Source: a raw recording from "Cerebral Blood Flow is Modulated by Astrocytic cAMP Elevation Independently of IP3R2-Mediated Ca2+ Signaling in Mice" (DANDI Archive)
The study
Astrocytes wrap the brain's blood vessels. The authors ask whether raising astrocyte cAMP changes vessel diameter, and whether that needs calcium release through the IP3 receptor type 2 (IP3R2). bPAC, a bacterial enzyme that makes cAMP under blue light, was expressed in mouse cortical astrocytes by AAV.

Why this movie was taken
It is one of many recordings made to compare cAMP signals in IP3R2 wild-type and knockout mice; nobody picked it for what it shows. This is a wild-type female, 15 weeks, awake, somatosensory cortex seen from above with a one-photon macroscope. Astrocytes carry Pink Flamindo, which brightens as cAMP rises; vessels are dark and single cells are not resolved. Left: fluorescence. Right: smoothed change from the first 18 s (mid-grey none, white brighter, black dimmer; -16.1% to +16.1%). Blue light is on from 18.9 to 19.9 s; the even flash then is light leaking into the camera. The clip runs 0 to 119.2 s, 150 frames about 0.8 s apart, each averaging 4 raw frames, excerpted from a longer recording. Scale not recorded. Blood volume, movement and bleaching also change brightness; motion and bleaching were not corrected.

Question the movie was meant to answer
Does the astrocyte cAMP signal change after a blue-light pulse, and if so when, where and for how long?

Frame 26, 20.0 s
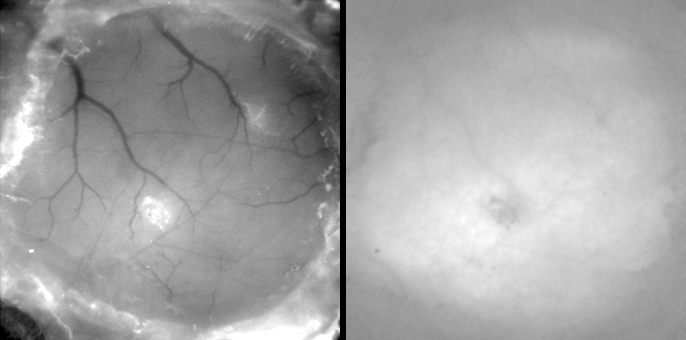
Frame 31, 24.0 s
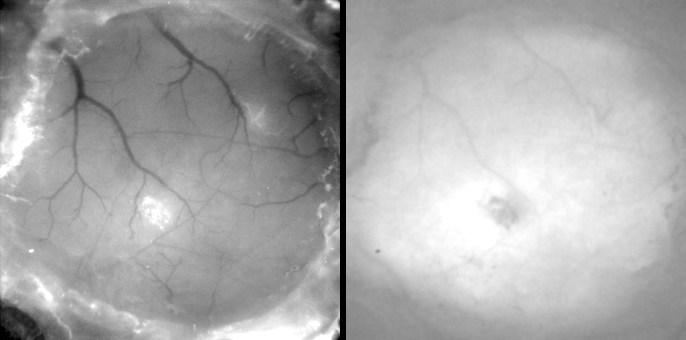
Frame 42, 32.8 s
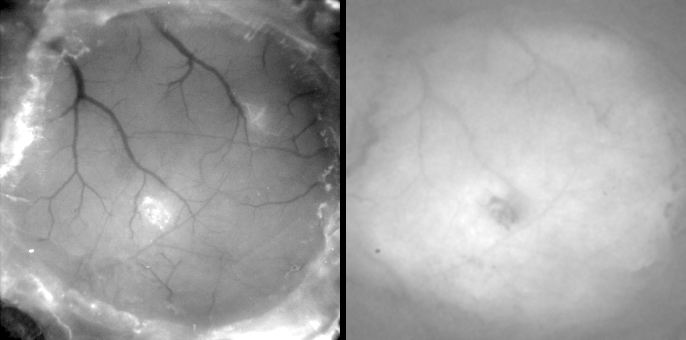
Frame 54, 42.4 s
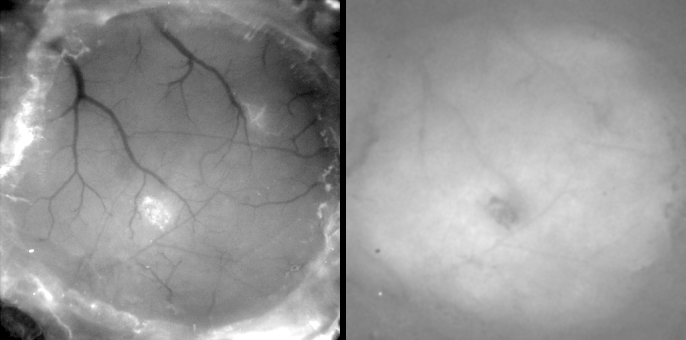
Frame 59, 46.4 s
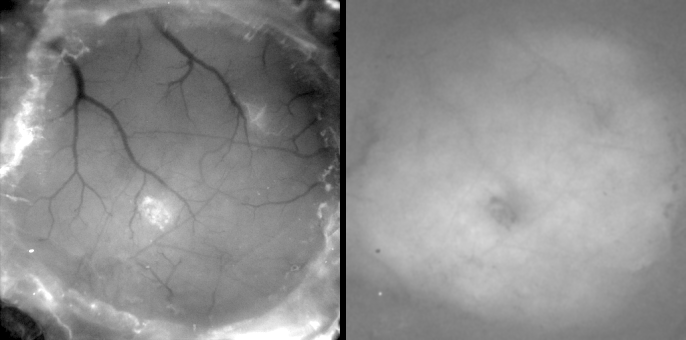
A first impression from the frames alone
The longest-lasting cAMP signal is not where the early rise was largest. Tissue on the spot's other side reaches the map's limit by 24 s, yet by about 64 s it has fallen below the patch near the margin, which keeps an excess until roughly 100 s. One pool decaying at a single rate would keep its rank order, so amplitude and duration must be set by different things. The notes say a second recording of the same mouse repeats the pattern and that the lasting patch received some of the strongest flash relative to resting brightness. One inference is that the sensor is near its ceiling early. Peak brightness would then follow the local sensor-to-background ratio, while duration follows the amount of cAMP made. Slower phosphodiesterase clearance in that patch is the main alternative. If duration carries the dose, comparing animals by peak alone could mislead.

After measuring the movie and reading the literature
Brightest astrocyte cAMP response is not longest
After a blue flash made brain astrocytes produce the messenger cAMP, the tissue that brightened most was not the tissue that stayed bright longest, but the recordings cannot settle whether uneven light, uneven enzyme or slower removal is the cause.

What could not be tested comes first. No file has moved or graded light, a phosphodiesterase inhibitor, bPAC histology, or a control without bPAC or light. The cause of the pattern is therefore open. The one available control for a shared gradient went against a specific light effect.

The pattern itself is real. Tissue on one side of the spot brightens most, then falls below the patch near the margin at 60 s; the patch leads by up to 3.6% and the excess is gone by 112 s. Both sites finish at the same level. With regions chosen on even frames and measured on odd frames, and no correction, the order still reverses, from -2.39 to +2.72% with pre-flash SD 0.17%. The reversal appears in 5 of 6 recordings from about 3 animals, including one knockout; it is strong in 3 recordings from 2 animals, and the sixth is too weak to judge. Clipping is avoided by the fluorescence panel, and averaging or resizing cannot reverse such a broad, slow order. The excerpt's end at 119 s makes absolute durations uncertain: the same region has a half-decay of 33.7 or 43.0 s depending on correction.

In three recordings duration is nearly unrelated to peak but closely follows the flash (rho 0.84-0.86 with both corrections). That looks like dose setting duration. However, position alone predicts duration better than light does, and once a smooth position trend is removed the flash relation nearly vanishes (partial r -0.03 to 0.21). The two compared regions had almost equal raw flash, duration rises steeply beside the spot where leak is gentle, and in two other recordings leak explains only 59 and 14%. Duration maps resemble each other across animals (0.77-0.93), which fits either a rig-fixed light pattern or shared anatomy.

I still favour light dose for the broad gradient, at about 45%, because rotated flash maps fit less well and the dose link is established in cells. Slower clearance, uneven bPAC and a depth or anatomical gradient remain. Residual structure repeats within a mouse but not between mice, suggesting a local tissue or expression factor. A sensor ceiling is not shown.

The nearest paper opened, PMC13360413, shows a plateau in amplitude with stronger light and extended recovery after saturating pulses; PMC5544736 reports that peak and duration depend on light with this enzyme and sensor. What remains new is the spatial reversal within a window. The source paper could not be read. The useful message is a caution: in these recordings peak and duration rank tissue differently.

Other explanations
1. Slower clearance in the patch, or faster near the spot: about 20% as main cause, about 50% as local contributor. For: short duration around bright spots; residual after leak repeats within the mouse (0.78) and between 319 and 316 (0.67), but is -0.20 to 0.34 between animals; B decays as a roughly 1.3x stretch of A. Against: no inhibitor test; shift fits as well.

2. More bPAC in the patch: about 15%. For: near-equal raw flash in A and B. Against or missing: bPAC not measured; duration maps alike across animals (0.77-0.93).

3. Anatomical or depth gradient shared by windows, with one-photon summation over depth: about 15%. For: duration maps alike across animals, and position beats leak. Untested: depth is not resolved.

4. Bleaching, blood volume, movement: under 5%. Equal end levels, shifts at most 0.1 px in sampled frames, swap seen uncorrected. Blood volume is not formally excluded.

5. Blue-light photoswitching of the sensor: under 5%. No sensor-only control here; the Pink Flamindo paper reports little increase without bPAC.

6. Display, averaging or excerpting as the source of the swap: under 2%. Clipping is avoided by the left panel. Four-frame averaging (0.8 s) and resizing are far finer than the 40 s, broad effect and cannot reverse order. Averaging does mix light leak with early cAMP in frame 25, and the excerpt ends at 119 s, so absolute durations and the late baseline are uncertain.

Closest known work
Nearest: PMC13360413 (opened, passages). bPAC-F198Y with Epac_red4 in cultured cells: response graded with light and reaching a plateau; two saturating pulses give a plateau and an extended recovery of about 400 s. Same: amplitude saturates and strong light is followed by long recovery. Differs: cells, another sensor, dose varied in time, no spatial rank swap.

PMC5544736 (opened, passages): Pink Flamindo with bPAC in HeLa cells; peak amplitude and duration depend on light duration. Same sensor and enzyme. Differs: both depend on light, in cultured cells.

PMC8522238 (opened, passages): longer pulses give larger, longer cAMP currents in neurons; amplitude can saturate.

PMC8760681, PMC7283606, PMC4298566 (opened, passages only; searched terms gave nothing relevant or no match).

PMC6981284, PMC12554215 (not opened): astrocyte cAMP in vivo; red-light cyclase in astrocytes.

Left as new: only the spatial reversal of peak and duration inside one cortical window.

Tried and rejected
- My first draft gave light dose about 70%. The position control does not support that; lowered to about 45%.
- Flash after removing quadratic position: partial r -0.03 to 0.21 in the three clear recordings; 0.11, 0.49 and 0.06 in 316, 319 and 276.
- High-pass maps: half-decay against flash only 0.26-0.40.
- Raw flash in A against B: nearly equal.
- Residual frame-26 leak: inconsistent, 0.90 to -0.65.
- Over-subtracting cAMP from flash in 316 drives its correlation to -0.33.
- Shift against stretch: indecisive.
- Another mouse's flash predicts duration about as well (0.67-0.91), so own light is not singled out.
- Weak recording 276: half-decay against flash 0.49-0.57; not informative.
- The two brightest peak octiles weaken the flash relation: main 0.76, 0.45; 290 0.72, 0.29; brightest in 259 0.77.

